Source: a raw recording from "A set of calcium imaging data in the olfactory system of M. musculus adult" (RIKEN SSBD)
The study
In vivo two-photon GCaMP imaging of sensory neuron cell bodies, their axon terminals in glomeruli, and mitral/tufted cells in adult mice. The collection was made to compare activity during nasal airflow (natural breathing, artificial sniffing or continuous flow) and during odors at several dilutions.

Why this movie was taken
It is one airflow trial of many; the same series includes amyl acetate trials. It shows olfactory bulb glomeruli, with signal inferred to come from mitral/tufted cell dendrites (GCaMP variant not recorded). Artificial sniffing is inferred at one cycle per 0.6 s. The stimulus is an increase in nasal airflow, rates unknown; onset at about 43 s is only inferred from sampled trials, and its end is not given. Both panels show the same 509 x 24 µm strip (0.66 µm per pixel, enlarged 3x). Top: gray fluorescence, lightly smoothed. Bottom: dF/F against the mean of 36-41 s, blurred by 4 µm: black no change, red +30%, yellow +80%, white +150% or more, blue -25%, cyan -50%. Frames are 0.106 s apart, each the mean of 3 scans, covering 36.0-63.9 s of a 70 s recording. No motion or bleaching correction, so tissue shifts can mimic signal changes.

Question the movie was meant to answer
Does glomerular calcium signal change when nasal airflow is increased, and if so where, when and in which direction?

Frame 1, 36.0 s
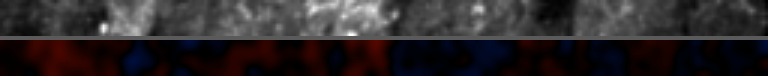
The strip cuts through a row of olfactory bulb glomeruli, the neuropil balls where sensory axons sharing one odorant receptor type contact the dendritic tufts of mitral and tufted cells. GCaMP here probably reports calcium in those tufts, which rises with synaptic input and with spikes that spread back into the dendrites. The brighter, finely mottled patches, some 35-60 µm across, fit individual glomeruli or parts of them, and the darker gaps are probably periglomerular borders or vessels. Resting brightness also reflects expression level and dye-free tissue, so a bright patch is not necessarily an active one.

Other work shows that many olfactory sensory neurons respond to mechanical force as well as odorants, so airflow alone can drive bulb input at each inhalation. Local interneurons then shape that input, so mitral/tufted output could rise in some glomeruli and fall in others. Raising the flow tests this without added odor.

At 36.0 s the network is in its baseline state, presumably under regular artificial sniffing. Calcium lies close to its reference mean, with weak rises in some glomeruli and weak dips in neighbours. These could be sniff-locked or spontaneous fluctuations, noise or slight tissue movement; one frame cannot separate them.

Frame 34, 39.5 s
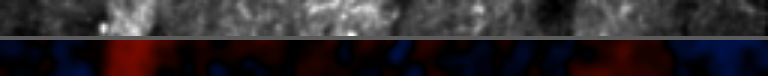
The resting bulb already pulses with the inferred sniff cycle, while one glomerulus follows a slower rhythm of its own. Across the neuropil between the spot glomerulus and the brighter region, the brighter region itself, tissue past the dark gap and dim neuropil on the bright spot's far side, calcium swings by about 3-4% either way every 0.6 s. The far-side neuropil peaks about 0.2 s after the adjoining neuropil. Such delays are hard to produce by one tissue movement and fit inhalation-timed input arriving at different latencies. In other work, odorless airflow alone entrains mitral cell firing [PMC3027679].

The glomerulus beside the spot fluctuates as a unit: its tufts sit about 10% below reference at 36.6-37.2 s, rise to about 10% above at 37.8-38.0 s, return near it by 38.2 s and are up about 13% at 39.5 s. The change fills the patch and stops at its borders. Mitral/tufted cells of one glomerulus share receptor input and, in other work, electrical coupling, so their dendrites could rise together. This precedes the inferred step, so it is spontaneous or driven by unchanged airflow. Later responses must exceed both this slow swing and the sniff beat.

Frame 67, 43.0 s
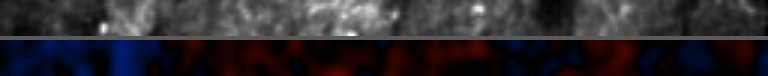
The slow swing in the glomerulus beside the bright spot reverses, while the sniff beat continues around it and no airflow response has begun. Its tuft calcium peaks about 17% above reference at 39.7 s, falls to about 5% by 40.0 s and baseline by 40.6 s, rebounds briefly to nearly 10% at 40.8 s, then sinks to about 10-13% below by 42.8 s and is still about 7% down at 43.0 s. The quick first drop fits input ending and calcium being cleared, with the indicator's own decay adding to it. The slower sag probably reflects weaker receptor drive or more local inhibition, and returns the tufts to about their level at 36.6-37.2 s.

At 41.8 s the adjoining neuropil is about 6% up while dim neuropil on the spot's far side is about 3% down. This is their usual 0.2 s lag within each 0.6 s cycle rather than a separate event. The brighter region reaches 8% at 42.6 s, its highest baseline beat so far. Because the glomerulus dips before the inferred step, that dip belongs to baseline variability.

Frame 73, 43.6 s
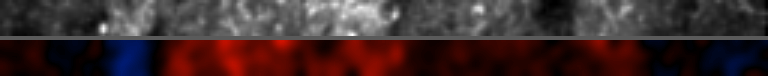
The first airflow response appears: the sniff beat that was due now drives several territories at more than twice its baseline strength. Calcium in the adjoining neuropil jumps from about 3% below reference at 43.4 s to 9% above at 43.5 s and 14% at 43.6 s, against baseline peaks of no more than 6%. The brighter region climbs from about 6% below to 11% above, with smaller gains past its far border and past the dark gap. Keeping the beat's timing while enlarging it fits each inhalation recruiting more sensory input, perhaps mechanically evoked. The dip at 43.3-43.4 s in the neuropil about to rise is the ordinary trough of that cycle.

The glomerulus beside the spot instead touches about 15% below reference at 43.5 s and is 8% below at 43.6 s. It was already low for about two seconds, so this need not be new inhibition by its neighbours.

The tissue jolts by about half a micrometre at 43.4-43.5 s. That lateral shift is too small to produce the territory-wide rise, but a brief focus change is not excluded, so persistence matters.

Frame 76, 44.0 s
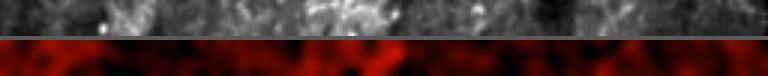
Recruitment broadens across the bulb in a staggered order, and the early contrast between neighbouring glomeruli fades. The adjoining neuropil, first to rise, peaks at 43.6-43.7 s and is already weakening. The dim neuropil on the spot's far side follows about 0.2 s later, reaching about 15% above reference at 43.9 s, its usual lag in the baseline sniff cycle but some three times its usual height. The far end of the strip turns from a slight dip to nearly 10% up by 44.0 s. Neuropil past the brighter region's border, almost silent before, rises briefly to about 9% at 43.9 s.

The brighter region holds near 15%, strongest at its far edge, so its response outlasts the adjoining neuropil's. The glomerulus beside the bright spot comes back from 8% below reference to slightly above it by 43.9 s. Because it had been mostly low for about two seconds before the step, this ends a baseline sag and does not demonstrate a brief inhibition.

Staggered, sniff-locked receptor input explains the order better than tissue shift. Whether it persists beyond one sniff remains untested.

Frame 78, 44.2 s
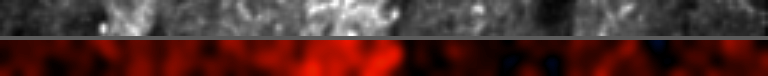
A second sniff now adds to the first, most strongly in the brighter glomerular region. Its tufts climb from about 14% to 24% above reference between 44.0 and 44.2 s, with the rise filling most of the region and still stopping sharply at its far border. Because the region had barely decayed since 43.7-43.9 s, the new input lands on calcium, or GCaMP signal, that has not cleared. A shared increase in receptor drive, perhaps evened out by coupling among sister mitral/tufted dendrites, fits this better than tissue shift, which is under half a micrometre here.

The adjoining neuropil also turns up again, from about 7% to 12%, roughly 0.6 s after its first peak. Dim neuropil on the bright spot's far side meanwhile falls from about 13% to 6%, which is its trough in the cycle. Its gain therefore cannot yet be called over. The glomerulus beside the spot edges up to about 10%, still within baseline variability. Beyond the sharp border, scattered small dips look like noise rather than inhibition.

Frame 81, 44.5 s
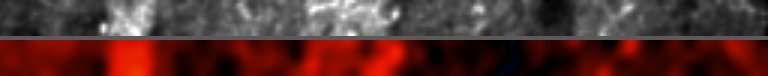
The glomerulus beside the bright spot is now strongly recruited, making it the most active part of the strip. Calcium in its tufts climbs from about 10% above reference at 44.2 s to about 20% at 44.3-44.4 s and just over 30% by 44.5 s, nearly twice its largest baseline rise. The rise fills the patch, about 35 µm across, and stops at its borders, which favours shared receptor drive to sister mitral/tufted dendrites over tissue shift.

This glomerulus responds almost a second after its neighbours. Slow recruitment, release from inhibition or one of its own slow upswings adding to the airflow input could each explain the delay. Its low level a second earlier began before the step, so it is not good evidence for an inhibitory first phase.

The brighter region slips from about 25% to just under 20%, staying strongest at its far edge. Dim neuropil on the spot's far side rises again to about 13%, 0.6 s after its 43.9 s peak. It kept this spacing before the step too, so the airflow has strengthened an existing sniff beat rather than started one.

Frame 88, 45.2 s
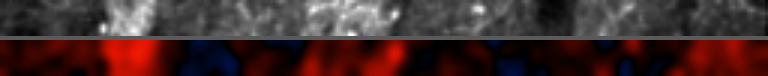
Calcium in the glomerulus beside the bright spot now rises and falls with the inferred sniff rhythm, on a raised floor. Its tufts drop from just over 30% above reference at 44.5 s to about 17% at 44.8 s, jump back to 32% by 45.0-45.1 s, then ease slightly. Before the step it showed almost no sniff beat. A fresh burst of receptor input with each sniff is therefore probably new drive from the airflow, and incomplete calcium clearance, plus slow GCaMP decay, keeps the trough well above baseline. Dim neuropil on the spot's far side peaks together with it at 45.1 s.

The brighter region follows the beat too, but on a falling floor: it dips to about 15% at 44.6 s, returns to 20% at 44.8-44.9 s and sinks to 10% by 45.2 s, with its edges staying higher. Adaptation of sensory input or growing inhibition could lower the floor.

The adjoining neuropil peaks at 44.8 s and returns to about its reference level by 45.2 s, with one patch slightly below. This is its ordinary trough, so lateral inhibition from the bursting glomerulus is not needed to explain it.

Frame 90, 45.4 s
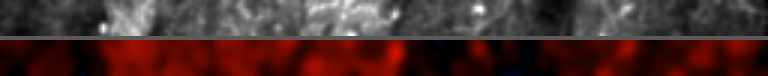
Neighbouring glomerular territories peak at different points in the same sniff, with the adjoining neuropil leading. In the glomerulus beside the bright spot, tuft calcium falls from about 27% above reference to 22% at 45.3 s and 17% at 45.4 s, a decline that fits the end of a sniff-driven burst and calcium clearance. Over the same 0.2 s the adjoining neuropil climbs from about baseline to 13% above, and the sagging brighter region edges up from about 10% to 13%. The rise still ends sharply at that region's far border.

This is a phase difference rather than a true opposition. The adjoining neuropil has peaked 0.6 s apart since the step, about 0.2 s ahead of this glomerulus and of the dim neuropil on the spot's far side. Its lead over the far-side neuropil was already present in baseline sniffs. Different travel or response times of sensory input, or inhibition that delays some mitral/tufted cells, could set the order. In other work, inhalation-linked responses also differ widely in latency between mitral/tufted cells within one preparation [PMC6597857]. A single focus change would struggle to produce fixed lags between territories.

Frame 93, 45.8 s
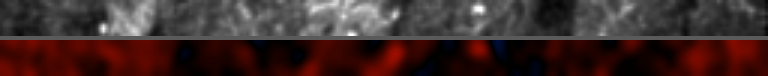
The sniff rhythm continues, but this burst recruits the glomerulus beside the bright spot less strongly. Calcium in its tufts rises from about 17% above reference to 24% at 45.5 s, about 0.5 s after the last peak, then drops to about 10% by 45.8 s. A lower peak and a lower trough suggest the raised floor is eroding, perhaps through receptor adaptation, presynaptic inhibition of sensory terminals or burst-to-burst variation.

Dim neuropil on the spot's far side climbs from about 4% to 13% at 45.7 s, another beat 0.6 s after the last at almost the same height, so the sensory drive itself has not faded there. The adjoining neuropil falls from 13% back toward baseline by 45.8 s, again leading the far side by about 0.2 s. The brighter region weakens from about 13% to 7%, with its far edge still at about 12%.

Beyond that region's border, a bright cell-sized body stays nearly 10% up without following the beat, so not every element of the strip is sniff-locked. Sideways movement at this rhythm is below 0.1 µm, though a small focus change could still contribute.

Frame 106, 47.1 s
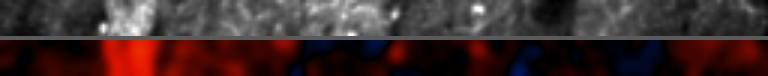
The glomerulus beside the bright spot goes through another burst, then builds a stronger one, so its drive is not simply adapting. Calcium in its tufts falls to about 6% above reference at 46.1 s, reaches 25% at 46.3 s and drops to about 10% at 46.6 s. It then climbs over half a second to nearly 30% by 47.1 s, filling the patch up to its borders. Peaks 0.8 s apart do not fit the 0.6 s sniff. A slower fluctuation like the one seen before the step is probably mixing with sniff input in this glomerulus.

The rest of the bulb keeps strict time. The adjoining neuropil peaks at about 12% at 46.1 and 46.7 s and returns near baseline between, and the far-side neuropil follows each peak by 0.1-0.2 s. Their apparent opposition to the glomerulus comes from these different rhythms and needs no inhibition between them.

The brighter region loses its early rise: from about 12% at 46.1 s it falls through reference to about 5% below at 47.0 s, still rippling with each sniff, while its far edge stays slightly above. Adaptation of its input or slowly growing inhibition could explain the decline.

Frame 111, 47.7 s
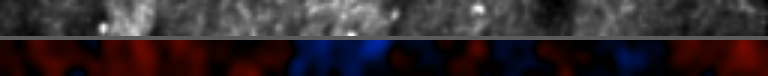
The burst in the glomerulus beside the bright spot ends, and the brighter glomerular region falls below its baseline. Tuft calcium in the first drops from about 29% above reference to just over 20% by 47.2-47.4 s, rebounds to 25% at 47.5 s, then falls to about 9% by 47.7 s. The rebound coincides with the sniff beat in the far-side neuropil, so a sniff-timed input probably rides on the decay of a larger, slower burst.

The adjoining neuropil peaks at about 12% at 47.2-47.4 s and falls to 2% by 47.6 s, its usual beat. It happens to decline along with the glomerulus this time, as two different rhythms sometimes will.

The brighter region, 25% up at 44.3 s, touches about 4% above reference at 47.2-47.4 s and sinks to about 6% below by 47.7 s, deeper in patches, as its active far edge fades. The loss has been gradual, about a 30% swing over some 3.5 s while neighbours kept pulsing. Receptor adaptation or interneuron inhibition specific to this territory would fit. Structures hold position laterally, and uniform bleaching would not spare the neighbours.

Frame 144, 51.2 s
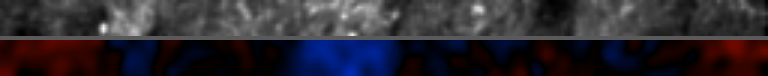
The bulb settles into a lasting split: tufts in the brighter glomerular region drift further down while most other responding territories keep pulsing above baseline. The adjoining neuropil peaks at about 10-12% every 0.6 s and returns to baseline between beats. Far-side neuropil follows 0.2 s later, averaging about 5% up, and the strip's far end stays about 7% up. Sensory drive is therefore still raised some 8 s after the inferred step.

The brighter region ripples with the same beat on a sinking floor. Its peaks still reach about reference at 47.9 and 49.2-49.3 s, but fall to about 6% below by 50.3 s and its troughs deepen to about 12% below by 51.2 s, across some 65 µm. Sniff input still arrives, so growing inhibition or declining receptor drive fits better than a silenced glomerulus.

Tufts beside the spot dip just below reference at 48.3 s, burst to 23% at 48.7 s, then give smaller peaks at 49.3, 49.9 and 50.5 s and dip again at 51.2 s. That 0.6 s spacing shows sniff input riding on a slower swing. The raised floor between bursts has gone. The bordered, unlike changes argue against uniform bleaching.

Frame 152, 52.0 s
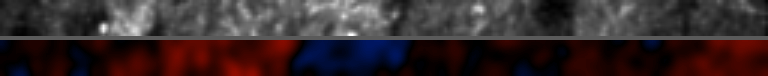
The adjoining neuropil continues its strong sniff beat right beside the depressed brighter region. Its tuft calcium rises from near baseline at 51.2-51.3 s to about 11% above reference at 51.5 s, returns to baseline by 51.8 s and is back at 10% by 52.0 s, the same 0.6 s spacing it has kept throughout.

The brighter region stays below reference but follows the same beat, slightly later: about 14% down at 51.3 s, 5% down at 51.6 s, 11% down by 51.8-51.9 s and 5% down again at 52.0 s. Sniff input therefore probably still reaches these tufts, at close to its baseline strength, riding on a floor lowered by tonic inhibition or weaker background drive. The sharp border between the two territories persists, and so does the lag, which makes a shared focus movement an unlikely source of both.

The glomerulus beside the spot is about 10% down at 51.3-51.4 s and edges just above baseline by 52.0 s, still following its slower swings. Dim neuropil on the spot's far side peaks at 51.6-51.7 s, keeping its lag of about 0.2 s behind the adjoining neuropil.

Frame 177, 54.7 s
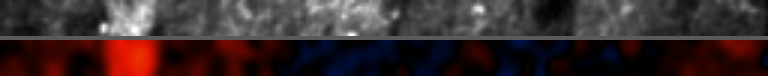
The glomerulus beside the bright spot fires one of its strongest bursts so far after a quiet spell. Its tuft calcium makes modest peaks of about 12% at 52.3 s and 11% at 53.0 s, one sniff apart, hovers around reference from 53.2 to 54.2 s, then climbs over about 0.4 s to 31% by 54.7 s. The burst fills the patch and barely touches its neighbours, which favours synchronous drive to sister dendrites over focus change. So strong a response some 11 s after the step means lasting adaptation cannot explain the earlier loss of its raised floor. Fluctuating drive or inhibition, as in the slow swings seen before the step, fits better.

The adjoining neuropil does not herald or oppose it: it simply peaks every 0.6 s, at about 13% at 53.8 s while the glomerulus is quiet and 12% at 54.5 s as the burst begins.

The brighter region ripples between about 10% below reference and just under it, slightly shallower than at 51.3 s. Tissue past the dark gap dips with it at 52.4 and 54.2 s, both sniff troughs. The strip's far end stays about 8-9% up.

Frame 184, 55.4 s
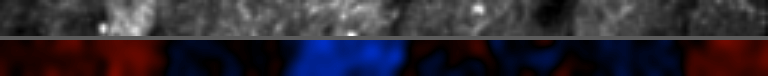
The burst in the glomerulus beside the bright spot ends while tufts in the brighter region sink into one of their deepest dips. Calcium in the first holds just over 30% above reference through 54.9 s, is still 26-29% up at 55.0-55.2 s, then falls to about 20% by 55.3 s and 11% by 55.4 s. The plateau of half a second, nearly one sniff, suggests sustained input before clearance took over, with GCaMP decay setting part of the slope.

The brighter region reaches about 9% below reference at 54.9 s, eases to about 6% at 55.1 s and deepens to 14% by 55.4 s, ending sharply at its far border. It is deepest after the burst has largely faded, so inhibition driven directly by that neighbour is not a sufficient explanation; weaker receptor drive or local inhibition could contribute.

The adjoining neuropil peaks at 10% at 55.1 s, then slips just below baseline at 55.4 s. Troughs at 54.9 and 55.4 s appear across several territories at the sniff spacing, so this dip combines the regular beat with the brighter region's lowered floor. Structures hold position laterally.

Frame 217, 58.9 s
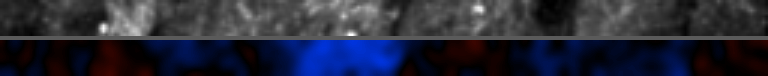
The airflow response ends: raised activity collapses across several separate territories within about a second, while the ordinary sniff beat carries on. Peaks in the adjoining neuropil fall from about 10% at 55.1 s to 8% at 55.6 s and 4% by 56.3 s, and later beats mostly stay near their size before the step. Far-side neuropil drops from about 5% up on average to about 2% below by 56.2 s, and tissue past the dark gap loses a few percent. Such near-synchronous loss after some 12 s of response fits the airflow step ending, near 55.5-56 s, better than adaptation, which should run at different speeds in different glomeruli. The strip's far end falls later, to baseline by 57.6 s.

The brighter region is pushed further down, from about 8% below reference at 55.8 s to 15% at 56.7 s and about 20% at 58.4-58.5 s. Losing airflow drive on top of an already lowered floor, or inhibition outlasting the step, could do this.

The glomerulus beside the spot passes reference at 55.9 s, dips to about 20% below at 56.5 s and recovers by 57.0 s. Lost drive or feedback inhibition after its burst could each contribute.

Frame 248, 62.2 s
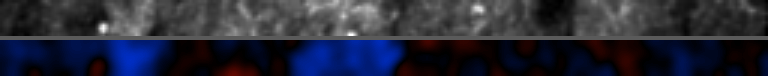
Tufts in the glomerulus beside the bright spot abruptly lose calcium while the rest of the bulb idles at its small sniff beat. This glomerulus rises briefly to about 11% at 59.0 s, then stays within about 7% of reference through 61.1 s. It falls to about 17% below by 61.6 s and remains nearly as low at 62.2 s. The dip fills the patch while the adjoining neuropil only ripples by a few percent and the spot holds position, which favours local inhibition or lost receptor drive over shared focus movement. It is only slightly deeper than this glomerulus's lows before the step, so it probably belongs to the same slow fluctuation. No strong burst precedes it, so feedback after a burst is not required for such pauses.

The brighter region eases from about 20% down to 11-14% by 60.0-60.6 s, deepens to 20% at 61.5 s and is 13% down at 62.2 s, with its sniff ripple still superimposed. Its depression has outlasted the loss of airflow drive by several seconds, which suggests persistent inhibition or reduced input. The 6% rise past the dark gap at 61.1 s is one sniff peak, so overall excitation remains weak.

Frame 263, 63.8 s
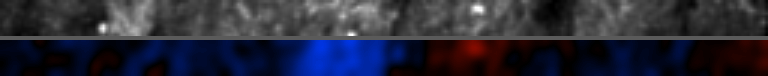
The glomerulus beside the bright spot ends its pause, while the brighter region stays suppressed and a weak excitation appears beyond its far border. Calcium in the first glomerulus's tufts recovers from about 15% below reference to 8% below by 62.5 s, then hovers at or just under baseline without a burst. Its dip was therefore a pause of about a second, like its earlier slow swings.

Neuropil past the sharp border climbs from baseline at 62.7 s to about 8% above on average at 63.5 s, easing to 4% by 63.8 s, strongest around a bright, cell-sized body. That territory shows almost no sniff beat, so this is probably a local, spontaneous event rather than an airflow response. Meanwhile the brighter region swings between about 10% and 18% down, shallowest at 62.4 and 63.5-63.6 s. Tissue past the dark gap dips at 62.7 and 63.3 s, again one sniff apart.

Across the trial, several territories rose together at 43.5 s and fell together near 55.5-56 s, with the sniff beat present throughout. The brighter region alone reversed into lasting suppression. With stimulus times unrecorded and one airflow trial, linking this to airflow remains an inference.

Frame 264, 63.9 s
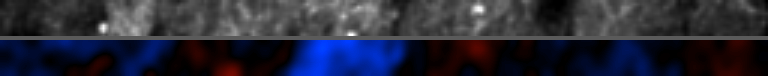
The bulb ends the movie in its resting sniff beat, with tufts in the brighter glomerular region still suppressed. Calcium there sits about 19% below reference at a sniff trough, with the far edge dipping to about 13%. That is within the ripple of the preceding seconds and does not show that suppression is spreading. Its persistence still fits tonic inhibition or reduced receptor drive. Neighbouring territories do not share the loss, which argues against uniform bleaching, though a slow local contribution is possible.

The adjoining neuropil flips from about 5% below reference to just above it, with one stronger patch. The upstroke comes on the expected beat after its 63.5 s peak, so a sniff-timed input is the simplest reading. The rise beyond the far border weakens to about 2% on average, and the glomerulus beside the spot remains slightly below baseline without a burst.

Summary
Each glomerulus gathers axons from sensory neurons sharing one receptor type and passes their input to mitral/tufted dendrites, while interneurons adjust the output. The GCaMP signal probably reports calcium in those dendrites. From the first seconds, several territories pulsed by about 3-4% either way every 0.60 s, the inferred sniff cycle, with fixed delays of up to 0.2 s between them. At 43.5 s, on the next beat due, the adjoining neuropil, the brighter region and then other territories rose together. Beats in the adjoining neuropil grew by about 40%, on a mean level raised by 6-9%, until about 55.5-56 s, when most territories fell back within about a second. The brighter region peaked near 25% at 44.3 s, crossed its baseline by about 47 s, drifted to about 10% below by 51 s and fell further after 55.5 s to about 15-20% below. The glomerulus beside the bright spot swung slowly on its own before, during and after (-13% to +17% before the step), with bursts to about 30% at 44.5-45.1, 47.1 and 54.7 s and pauses at 56.5 and 61.6-62.2 s.

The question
Yes for a timed change, with airflow as its likely but unproven cause. Signal increased at 43.5 s in the adjoining neuropil (to 14%), the brighter region (25%), the spot's far-side neuropil (15%), the far end (14%) and, more weakly, tissue past the dark gap (9%). Neuropil beyond the brighter region's border gave only a brief 9% rise. Most gains reversed near 55.5-56 s; the far end followed by 57.6 s. A trial of the same field with amyl acetate changes at these same two times, which supports an imposed step of about 12 s. The lasting decrease was confined to the brighter region. Its texture was preserved while it dimmed by about a quarter in raw brightness and its neighbours did not, which argues against sideways shift, focus loss or uniform bleaching as the whole cause. The tissue did jolt by about 0.5 µm at 43.4-43.5 s. That is too small to explain the responses by lateral movement, but axial movement was not measured. Stimulus times are unrecorded and this is one airflow trial.

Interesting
1. Airflow raised an existing sniff beat rather than creating one, and each territory kept its place in the cycle: the adjoining neuropil led and the far-side neuropil lagged by 0.2 s before, during and after the step. In other work, odorless airflow alone entrains mitral cells [PMC3027679]. I am confident of the timing, less so that it is all calcium. Recording nasal pressure, changing the sniff rate and imaging a calcium-insensitive label would test it.

2. The brighter region switched from excitation to suppression that outlasted the step. Receptor adaptation, presynaptic inhibition or tonic interneuron inhibition could do this. I am fairly sure of the reversal, unsure of the cause. It also fell below its baseline after the odor trial, so suppression after stimulation may be typical of it. Sensory-terminal imaging with and without GABA-B block would separate the causes.

3. The glomerulus beside the spot has large slow swings of its own. They also occur before the step, and in the odor trial they follow a nearly unrelated time course. Its 54.7 s burst is therefore probably not an airflow response, although its early rise and the sniff ripple it gained during the step may be. Shared input and coupled sister dendrites could synchronise it. Longer recordings without a step, and removal of connexin 36, would test this.

